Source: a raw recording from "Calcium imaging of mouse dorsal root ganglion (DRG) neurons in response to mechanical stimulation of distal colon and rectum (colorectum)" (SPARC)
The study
The authors record DRG sensory neurons while stimulating the attached distal colon and rectum (colorectum) mechanically and then chemically, to characterise colorectal afferents and map them across thoracolumbar and lumbosacral ganglia.

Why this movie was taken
It is one of many recordings across mice, ganglia and stimuli, not selected for its content. It shows a live ex vivo T13 ganglion, still connected to the colorectum, from mouse 20200329 (female, 18.5 weeks, zymosan group; the record does not explain the group). VGLUT2 neurons express GCaMP6f, brighter when calcium rises; only a small share of a ganglion's neurons serve the colon. The stimulus, inferred from the file name, is probably graded distension (steps from 15 to 60 mmHg); onset times are not recorded. Top: widefield fluorescence, reduced in size. Bottom: the same field, aligned, showing local rise over baseline relative to surroundings (black none, white 4%), lightly smoothed. It hides field-wide changes, and movement, focus shifts or drifting debris can light it up; rings or crescents during tissue shifts are probably dust. 175 frames, 0 to 34.8 s, one in 12 kept, so brief events may be missed. Scale unknown.

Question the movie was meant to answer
Do any neurons in this ganglion change their calcium signal during colorectal stimulation, and if so, where and when?

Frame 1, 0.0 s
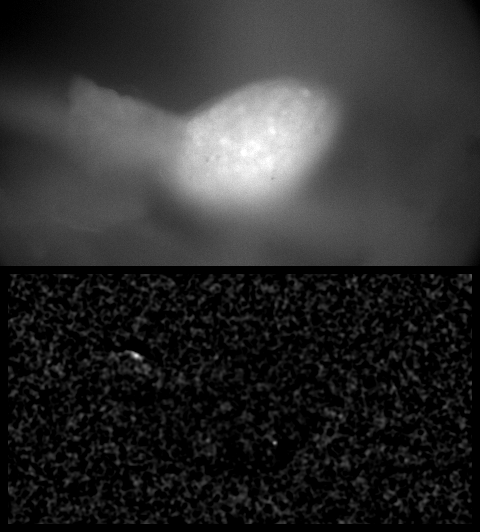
This T13 ganglion holds the cell bodies of sensory neurons, each with one axon that splits, sending a branch to the periphery and another to the spinal cord. Most express VGLUT2 and probably signal with glutamate, so GCaMP6f should report from many kinds of afferent, of which only a few reach the colorectum, in thoracolumbar ganglia mainly through the splanchnic nerves. When the gut wall stretches, mechanically gated channels in those endings depolarise them. Spikes travel to the ganglion and can invade the soma, where voltage-gated calcium channels open and GCaMP6f brightens within a fraction of a second, then fades more slowly. Distension, if that is the stimulus here, would test which somata respond and at what pressure.

For now the neurons appear to be at rest. The ganglion glows as a packed oval with some brighter somata, but steady brightness reflects indicator level, resting calcium and depth as much as activity. No soma-sized rise stands out from noise in the change map. Its strongest signal lies on the edge of the attached nerve or root, outside the soma-rich oval, where slight tissue movement is likelier than firing; a tiny point in the ganglion coincides with a dark speck, probably dust. Whether the stimulus has begun is unknown.

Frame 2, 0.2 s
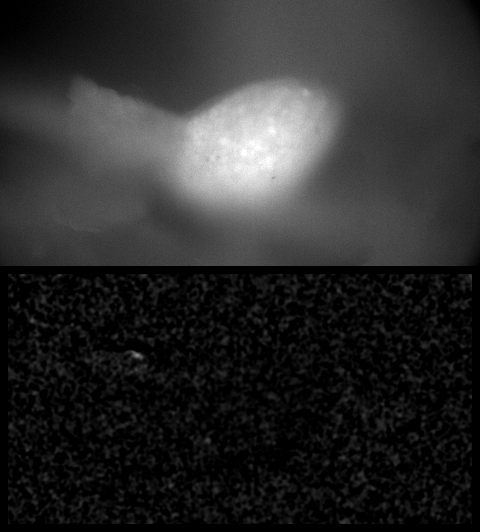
The neurons still appear to be at rest: over this fifth of a second no soma shows a clear calcium rise, and the brighter cell bodies keep the same pattern. GCaMP6f could reveal a strong burst of spikes in this time, but a few spikes in a deep or blurred soma could be lost in the noise, so this does not show that every afferent is silent.

The tiny point beside the dark speck has gone, which fits slight movement of dust better than a soma, where GCaMP6f usually takes longer to fade. The signal on the edge of the nerve or root persists in the same place but is weaker, again suggesting tissue movement. One faint spot within the ganglion, on the side toward the nerve, was present in both frames. It barely exceeds the noise and has not grown, so it is only a place to watch.

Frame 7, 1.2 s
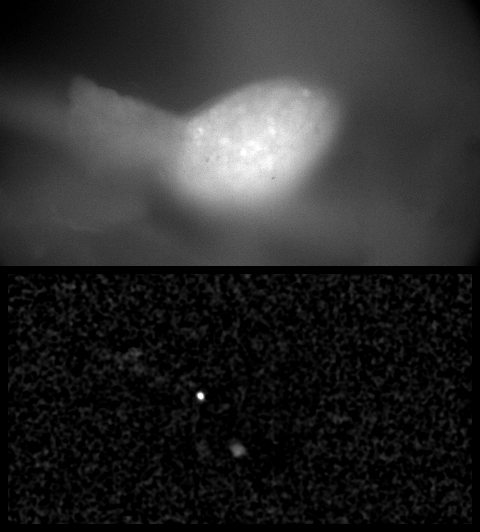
At least one sensory neuron has become active: a compact soma at the nerve-side end of the ganglion shows a calcium rise. It is barely detectable at 0.4 s, clear at 0.6 s and strong by 0.8 s, then stays high. The change map saturates at 4%, but in the direct fluorescence the soma has brightened by about 7% relative to its surroundings at 0.8 s and only creeps to about 8% by 1.2 s. A fixed, soma-sized rise that is fast and then levels off fits GCaMP6f reporting a train of spikes, with calcium entry coming into balance with clearance.

A second, broader and dimmer patch deeper in the oval has grown steadily since about 0.6 s, to about 2%. It is probably another neuron, blurred by depth, though a focus shift is possible. The similar timing suggests a shared drive, perhaps gut distension, but with onset unrecorded, spontaneous firing remains possible.

The faint nerve-side spot watched earlier fades after 0.4 s, as if a cell were clearing calcium from spikes before the recording began. A weak patch just beside the dark speck flickers at 0.6 to 0.8 s. Most other somata show no clear rise, and the nerve-edge signal still flickers like movement.

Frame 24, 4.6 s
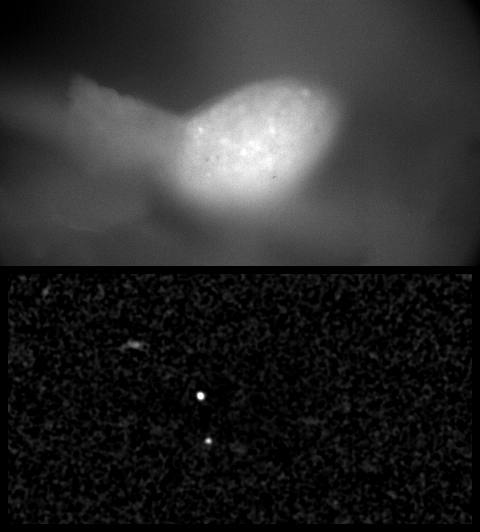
Different neurons now follow different time courses. The first soma stays above the map's ceiling throughout, but its direct fluorescence shows that it was not firing evenly: it falls from about 8.5% at 1.4 s to 5% at 2.2 s, then recovers to 8 to 9% by 2.8 s. A dip and recovery need a pause and new spikes, so slow calcium clearance alone cannot explain the long response; a slowly adapting afferent with uneven firing is likelier.

A second compact soma, also toward the nerve end, joins late: it is clear at 2.8 s, strong by 3.2 s, lower at 4.2 s and up again by 4.8 s. It lies where the faint spot of the first frames faded, so this cell had probably fired before. If gut pressure is rising, its later start could reflect a higher threshold, but pressure is not recorded.

The broad, deeper patch holds until about 3.6 s and is only a trace by 4.6 s, as expected if that neuron slowed and cleared its calcium. Another dim, broad patch, on the flank toward the far end, builds from 1.6 s, peaks near 2.2 s and fades by about 4 s; it is probably a further neuron, blurred by depth. The nerve-edge signal keeps shifting, which fits movement.

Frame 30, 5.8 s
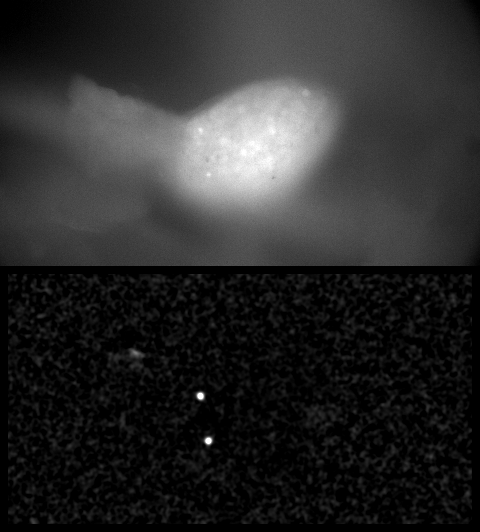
The second neuron has fired again: its calcium stays at a middle level, about 4 to 5% in the direct fluorescence, until 5.2 s, then reaches the map's ceiling at 5.4 s and nearly 11% by 5.6 s, while its soma becomes a distinct bright point. So fast a rise in one fixed cell, with its neighbour's position unchanged, fits a new burst of spikes opening somatic calcium channels better than movement. With its earlier peaks near 3.4 and 4.8 s, the cell now looks like an intermittent burster that does not clear its calcium fully between bursts. A further pressure step or a gut contraction could have re-excited its ending, but irregular firing under steady stretch would look similar.

The first neuron holds 9 to 10% in the direct fluorescence, the highest level it has reached, consistent with sustained firing and no adaptation yet. The broad, deeper patch has faded into the noise, so that probable neuron has largely cleared its calcium. A very faint haze toward the far end from about 5.4 s is too weak to call activity.

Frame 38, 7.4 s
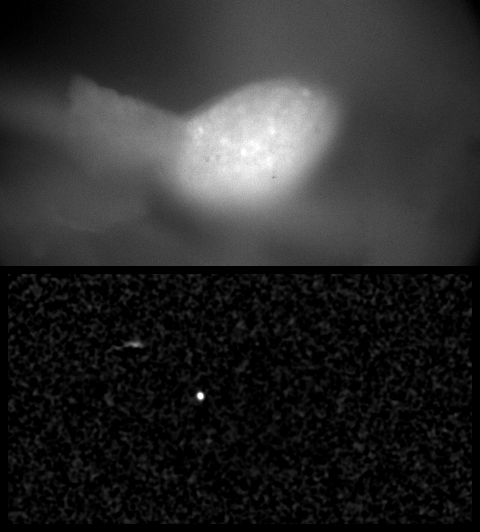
The second neuron has stopped firing, or nearly so, and is clearing its calcium. From a peak near 5.6 s its direct fluorescence falls smoothly, to half by 6.4 s and to about a tenth by 7.4 s, when the cell is almost lost in the noise of the change map. A fast rise followed by a smooth fall, halving in a little over half a second, is what a burst should leave as pumps and mitochondria remove calcium and GCaMP6f releases it. With at least two such episodes about two seconds apart, intermittent bursting still fits best; repeated gut contractions could drive it, but that is a guess.

This fall makes slow clearance a still weaker explanation for the first neuron, whose direct fluorescence has slipped only slightly, to about 8%, after more than six seconds. It is probably still firing, with at most slight adaptation. The faint far-end haze fades after 6.0 s, and no other soma has clearly joined.

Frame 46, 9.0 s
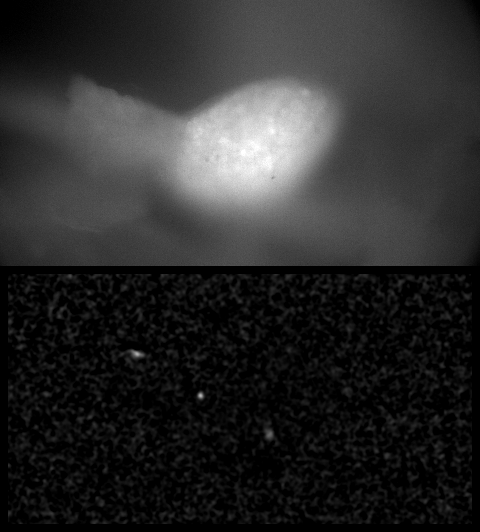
The first neuron has slowed or stopped firing and is now clearing its calcium. Its direct fluorescence holds about 8% until 7.6 s, is about 6% at 8.0 s and 3% by 9.0 s, while its spot in the change map drops below the ceiling at 8.8 s. The fall halves the signal in about a second, somewhat slower than in the second neuron but far too fast for clearance alone to have carried the preceding seven-second plateau. Repeated spiking must have sustained it. The ending may have adapted to stretch, or gut pressure may have dropped, but neither can be tested here.

As it fades, a dim soma-sized patch appears deeper in the ganglion, just detectable at 8.4 s and clear at 8.8 and 9.0 s. It rises where a weaker patch flickered at 0.6 to 0.8 s. It lies beside the dark speck, not on it, and the speck itself does not change, so another neuron beginning to fire is likelier than moving dust. The second neuron is back in the noise, and the nerve-edge signal still shifts like movement.

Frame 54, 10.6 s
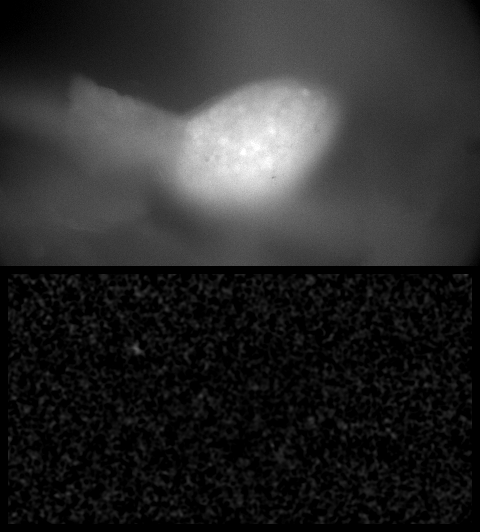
The ganglion has returned to near rest, as the first neuron finishes clearing its calcium without another visible burst. Its soma dims steadily from about 3% at 9.0 s to 2% at 9.8 s and a trace of about 1% by 10.6 s. From the end of its plateau the fall takes about three seconds, slower than the second neuron's. The first cell may have tapered its firing or had more calcium to pump out after its long response.

The dim patch beside the dark speck is strongest near 8.8 to 9.0 s, weakens through 9.6 s and is nearly gone by 10.0 s, while the speck keeps its outline. A short, weak burst in a deep neuron explains this better than moving dust.

No other soma clearly rises; at most a trace appears on the flank toward the far end at 10.6 s. The shared drive may have ended or the endings adapted; without a pressure record, these cannot be separated.

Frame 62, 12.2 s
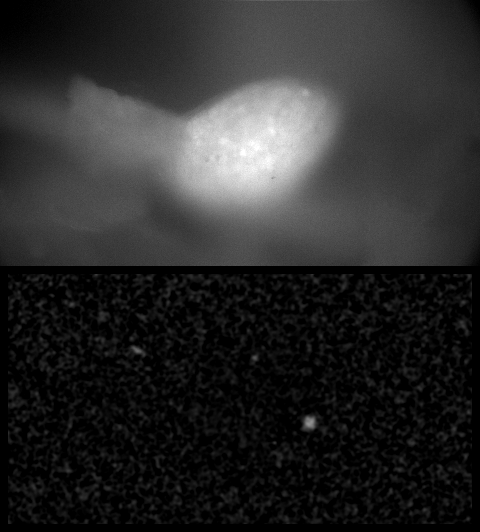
The ganglion's quiet was brief: a neuron on the flank of the oval, toward the end away from the nerve, is becoming active again. Its calcium is barely above noise at 10.6 s, clear by 10.8 s, holds a modest level to 11.6 s, then climbs to about 3% by 12.0 s and is only slightly lower at 12.2 s, below the map's ceiling.

This stepwise climb over more than a second is slower than the second neuron's last burst, and fits spikes at a modest rate adding calcium faster than it is cleared. The broad soma is hard to see in the direct fluorescence by eye, but the signal is fixed, grows and occupies the same place as the dim far-end patch that peaked near 2.2 s. So this is probably one neuron firing a second, stronger episode, not a cell first recruited once the others fell silent. Its episodes do not follow those of the first neuron, so it probably has a different drive; spontaneous firing is also possible.

A tiny point near the ganglion's upper margin emerges at 12.0 to 12.2 s, while faint flicker near the dark speck remains too weak to call activity.

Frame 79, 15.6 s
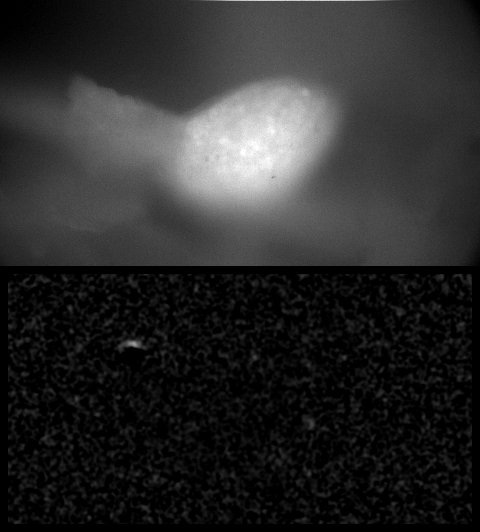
The flank neuron has slowed its firing and is clearing its calcium. Its signal is highest at 12.0 to 12.2 s, lower but uneven through 13.6 s, then sinks to a trace by 15.6 s. It halves in about two seconds, several times slower than the second neuron after its burst, although the peak here was lower, so clearance alone is an awkward explanation. Occasional spikes probably kept adding calcium as firing tapered, as in an adapting ending or one whose stretch is easing; slower calcium handling in this cell is also possible.

Another cell has probably joined. The tiny point near the ganglion's upper margin rises from 12.0 s, holds a plateau of 2 to 3% in both the change map and the direct fluorescence until about 15.2 s, and is lower but still present at 15.6 s. The tissue moves far too little to produce such a rise there by sideways shift, so a small or partly visible soma firing steadily is likelier, though a local focus change cannot be excluded.

The nerve-edge signal becomes a bright crescent paired with a dark one at 15.6 s, which fits displaced tissue or dust, not firing.

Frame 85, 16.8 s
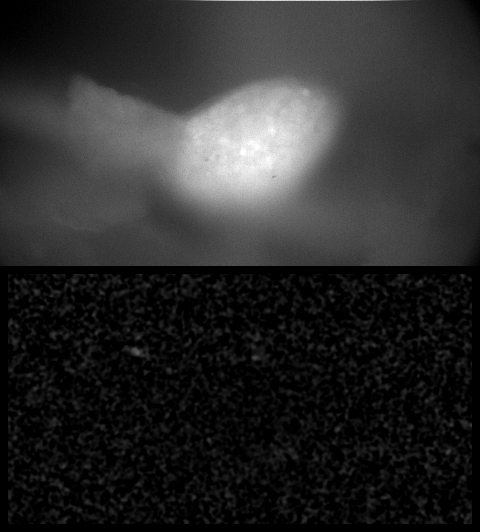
The flank neuron has finished clearing its calcium. Its last trace sinks from 15.8 s and merges with the noise by about 16.8 s, with no renewed rise, so its firing has probably stopped or dropped to spikes too sparse for GCaMP6f to show here.

The point at the ganglion's upper margin does not stop: it stays clearly above noise throughout, at roughly half its earlier height, recovering slightly at 16.0 to 16.2 s and easing again by 16.6 s. A signal at one fixed place for more than four seconds fits a small or partly hidden soma firing at a low rate. The nerve-edge crescent collapses over the same moments, so the tissue was probably shifting there, but the point does not collapse with it, which makes movement a weaker explanation.

None of the earlier strong responders clearly refires, which fits an eased stimulus or adapted endings.

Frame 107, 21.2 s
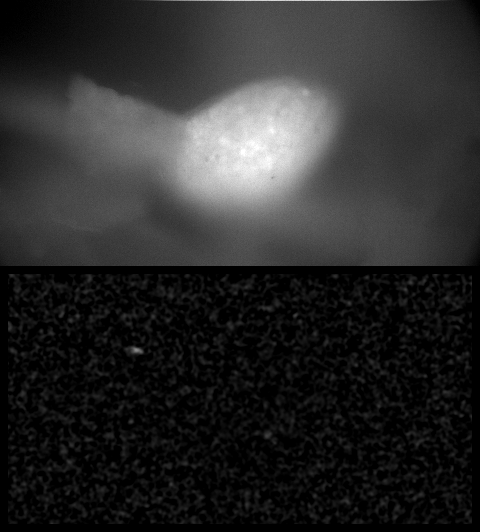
The second neuron has refired, after about ten seconds of near silence. Its compact point in the nerve-side part of the ganglion lifts from about 17.0 s, reaches nearly 5% in the direct fluorescence at 17.6 s and is gone by 18.8 s, at exactly the place where this cell burst earlier. The fall halves in about half a second, which matches its clearance after the larger burst near 5.6 s. Calcium entered for only a moment, so this was probably a short burst of a few spikes.

The upper-margin cell climbs again over the same moments, stays at 2 to 3% through 18.4 s, then fades and is lost by about 19.4 s. Its whole episode has lasted more than seven seconds, which favours slow, steady firing. Because the nerve-edge signal is strong at 20.4 s without it, the two are not closely linked.

Near-rest returns by 19.8 s. A weak patch then appears beside the dark speck from about 21.0 s, in the place that rose near 9.0 s, so the same deep neuron may be firing again; the speck itself keeps its outline.

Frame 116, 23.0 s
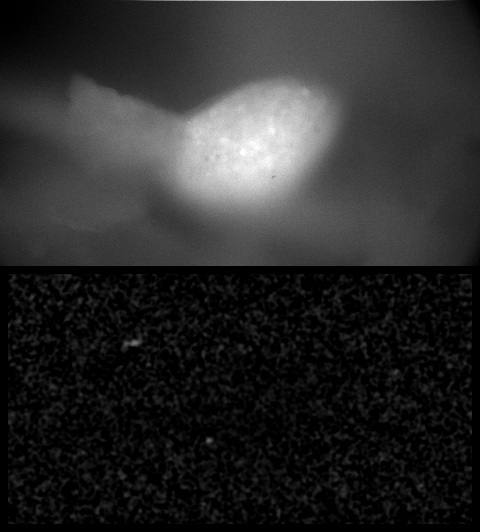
The second neuron starts to respond again at the very end of an otherwise quiet stretch. A compact point is just detectable at 22.8 s and clear at 23.0 s, when the direct fluorescence there is about 3% up, at the same place as this cell's earlier bursts. GCaMP6f can brighten this fast when a burst of spikes opens calcium channels in the soma. How long the burst lasts cannot yet be told, but its fixed place makes noise or dust unlikely.

The weak patch beside the dark speck peaks near 21.4 to 21.6 s, at a little over 1%, and fades by about 22.4 s. It lies apart from the speck, which does not change, and in the same place as the patch seen near 9.0 s, so a deep neuron firing weakly is the better reading. The nerve-edge signal keeps changing shape and shifting back and forth, like tissue movement. The first, flank and upper-margin cells stay silent, so any continuing stimulus is driving them too weakly to show here.

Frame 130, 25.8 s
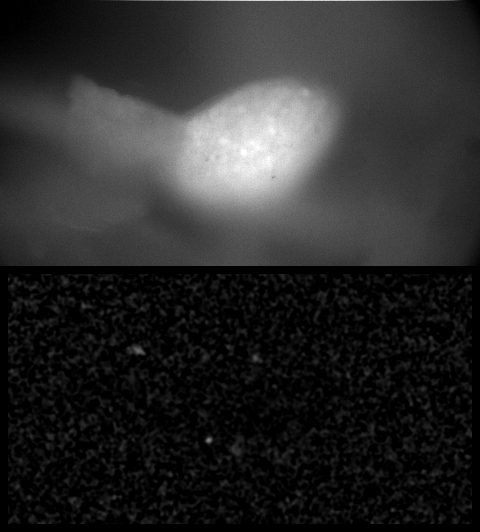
The second neuron is firing in repeated weak bursts. Its calcium holds about 2 to 3% from 23.0 to 23.8 s, falls within half a second to a trace at 24.2 to 24.4 s, then rises again from 24.6 s to about 5% at 25.2 s and is lower, but well above baseline, at 25.8 s. The hold needs continued spikes, and the second, larger rise needs a new burst to open the soma's calcium channels. The nerve-edge signal follows a different course, weakening as this point peaks, so shared tissue movement is a poor explanation.

A broad, dim patch beside it emerges at about 25.0 to 25.2 s and persists to 25.8 s, in the same place as the broad patch of the first seconds, so that deeper neuron is probably active again. The point near the upper margin also returns from about 25.0 s and reaches about 2% by 25.8 s. Three cells rising within half a second hint at renewed shared drive, perhaps from the gut, but pressure is unrecorded and chance overlap is possible.

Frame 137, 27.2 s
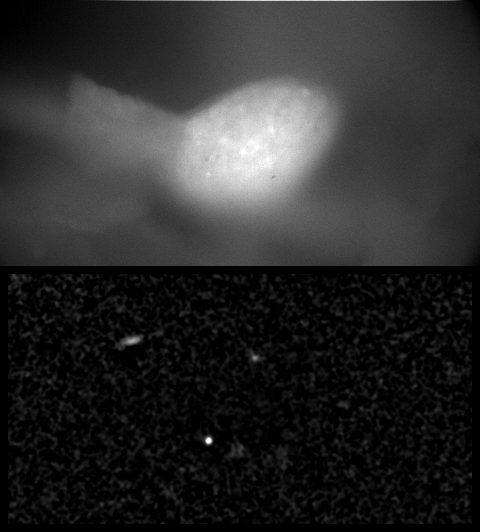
The second neuron has fired a stronger burst. Its calcium climbs steadily from 25.8 to 26.4 s, reaches the map's ceiling by 26.6 s and peaks near 10% in the direct fluorescence at 27.0 s, close to its height at 5.6 s, with its soma again a bright point. A slow climb followed by a jump suggests spikes becoming more frequent and then bursting. The nerve edge shifts at about the same time, so some movement is present, but this point stays round and fixed, and shifts of this size could not brighten it by more than a fraction of a percent.

The broad patch beside it is strongest at 26.4 to 26.8 s, then weakens slightly by 27.2 s, as if that deep neuron were slowing. The upper-margin cell also strengthens, to about 3% at 27.0 s, as high as in its earlier episode. Three cells peaking within a second fit a common drive, which distension could provide, but pressure is unrecorded.

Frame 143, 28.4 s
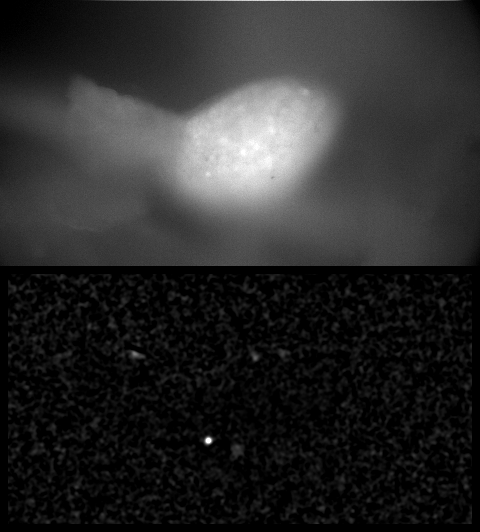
The second neuron is now firing steadily rather than in a short burst. Its calcium stays at the map's ceiling in every frame from 27.2 to 28.4 s, and its direct fluorescence, which is not clipped, fluctuates between about 6 and 9% without a downward trend. This cell has cleared earlier bursts to half in about half a second, so spikes must still be bringing calcium in. Movement is a poor explanation: the nerve-edge signal fades by 28.0 s and reappears displaced at 28.2 s, while this soma neither moves nor dims.

The broad patch beside it weakens to a minimum near 28.0 s, then recovers, so a deep neuron firing unevenly and a small focus shift both remain possible. The upper-margin cell holds at about 2%, only a little below its peak, so it too is still firing. A faint neighbour along that margin appears at 28.2 to 28.4 s, where a weak spot also showed at about 3.4 s; it may be another weakly active soma. Continuing gut stretch could sustain this firing, but pressure is unrecorded.

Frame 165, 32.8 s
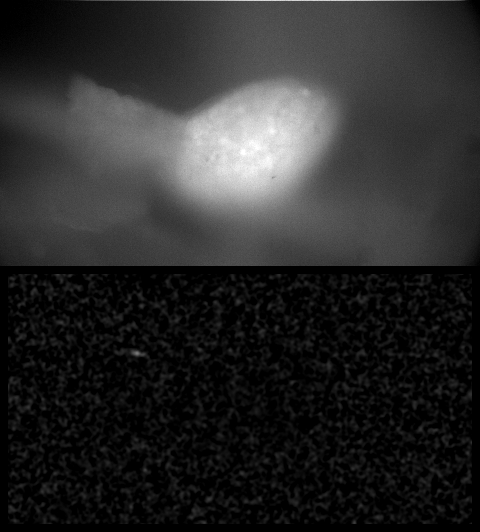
The second neuron has tapered its firing, stopped and cleared its calcium. Its direct fluorescence slips from nearly 9% at 28.8 s to under 5% at 29.4 s, recovers to about 6% at 29.6 s, then falls to 2% by 30.6 s and is lost by 31.4 s. The partial dip and recovery suggest a pause and a last few spikes before it stopped; a cell that halves its calcium in about half a second could not have held the preceding plateau without continued spiking. The nerve edge jumps at 29.8 s while this soma stays bright, so movement does not explain the loss. A brief trace of it at 32.2 to 32.4 s is too weak to call a burst.

The broad patch beside it strengthens at 29.2 s, is faint at 30.4 s, shows again at 31.2 s and is gone by 32.0 s. Because it outlasts its neighbour, it is not just scattered light from that soma; weak firing in a deep neuron is likelier, though focus changes remain possible. The upper-margin cell dips near 29.0 s, returns at nearly 2% from 29.4 to 30.4 s and is silent by 31.0 s; its faint neighbour fades by 29.0 s.

Near-rest has returned within about two seconds in all three cells, from eased gut drive or adaptation.

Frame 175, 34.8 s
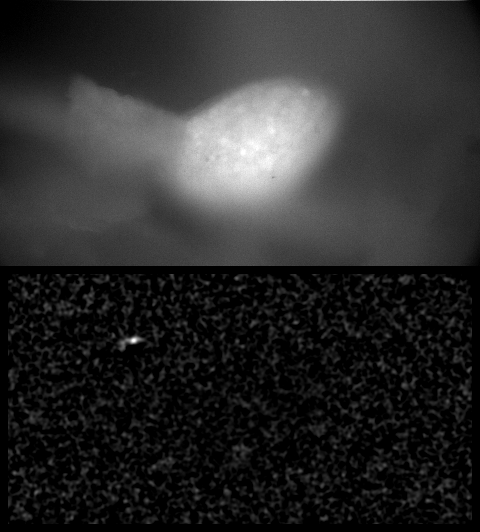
Two sensory neurons fired brief bursts almost together, then cleared their calcium. One is the second neuron again, in the nerve-side part of the oval: it is a trace at 33.4 s, clear at 33.6 s, near 4% at 33.8 s and gone by 34.8 s. The other is a compact soma toward the far end that had been silent until now. It is not the flank neuron, which lies several soma widths away; it is faint at 33.6 s, reaches about 3% at 33.8 to 34.0 s and fades to a trace by 34.6 s. Their quick rises and half-second fades fit a few spikes each, and the rises are too large for the slight tissue shift at this time. Shared timing hints at common drive, but one coincidence could be chance.

A faint broad patch returns near the place of the deep neuron from 33.6 s but stays close to noise, and the nerve-edge signal again fits movement.

Overall, a few neurons clearly changed calcium, in bursts or plateaus at different times and several of them repeatedly, while most showed no detectable change. Without a pressure record, none can be confirmed as a distension-sensitive colorectal afferent.

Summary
T13 sensory neurons send one axon branch to peripheral tissue and another to the spinal cord. Spikes reaching the soma open calcium channels, GCaMP6f brightens, and the signal fades as the cell clears calcium. One nerve-side neuron rose by 0.6 s, held 5 to 10% until about 7.6 s with a dip near 2.2 s, so it kept firing, and cleared by about 11 s. A second nerve-side neuron fired intermittently all through: bursts from 2.8 to 6 s, a short one at 17.6 s, weak bursts from 23.0 s, a plateau from 26.6 to about 29 s and a last burst at 33.8 s. A broad, deeper patch was active at 0.6–5 s and again at 25–31.6 s. A flank neuron was active weakly at 1.6–4 s and more strongly at 10.6–16 s. An upper-margin cell fired from about 12 to 19 s and 25 to 30.6 s. A compact far-end neuron fired once, near 33.8 s. Most somata showed no detectable change.

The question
The movie answers this partly. Neurons clearly changed calcium: the two nerve-side somata rise about 10%, and the flank, upper-margin and far-end cells rise 2 to 3% at fixed places, more than the slight sideways tissue movement could produce. The broad deep patch and a weak patch beside the dark speck are probably neurons, but focus changes are not excluded. The nerve-edge signal is probably movement. Whether colorectal stimulation caused any response remains unanswered, because pressure and onset are unrecorded. An earlier study with this kind of preparation used 5-second pressure steps (PMC6513768); no cell here shows a series of such steps. In another recording of this ganglion, labelled mucosal shear, the second, upper-margin and far-end neurons are active too, so their firing is not specific to distension and may be ongoing.

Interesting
1. Nearby neurons used different patterns, one a single seven-second response and the other separate bursts, and they cleared calcium at different speeds, halving in about one second and half a second. I am confident of the difference, not of its cause; repeated, pressure-logged distensions would test it.

2. The second neuron burst intermittently here and in the shear-labelled recording. In mice, afferents sensing both stretch and mucosal stroking are reported only in the pelvic pathway, not the splanchnic one that serves this ganglion (PMC6288476). Ongoing firing or another organ's input is therefore a fair guess. Gut contraction is less likely if the bath held nifedipine, as in the earlier study (PMC6513768). A long unstimulated recording, then cutting the nerve, would separate firing from the periphery and from the ganglion.

3. Several cells repeated. The second neuron, deep patch and upper-margin cell rose together near 25 s and stopped near 31 s, whereas the first neuron fired only once and the flank neuron at other times. A shared drive for the later group is plausible but rests on one overlap; repeated trials, retrograde tracing from the colorectum and no-stimulus controls would help.

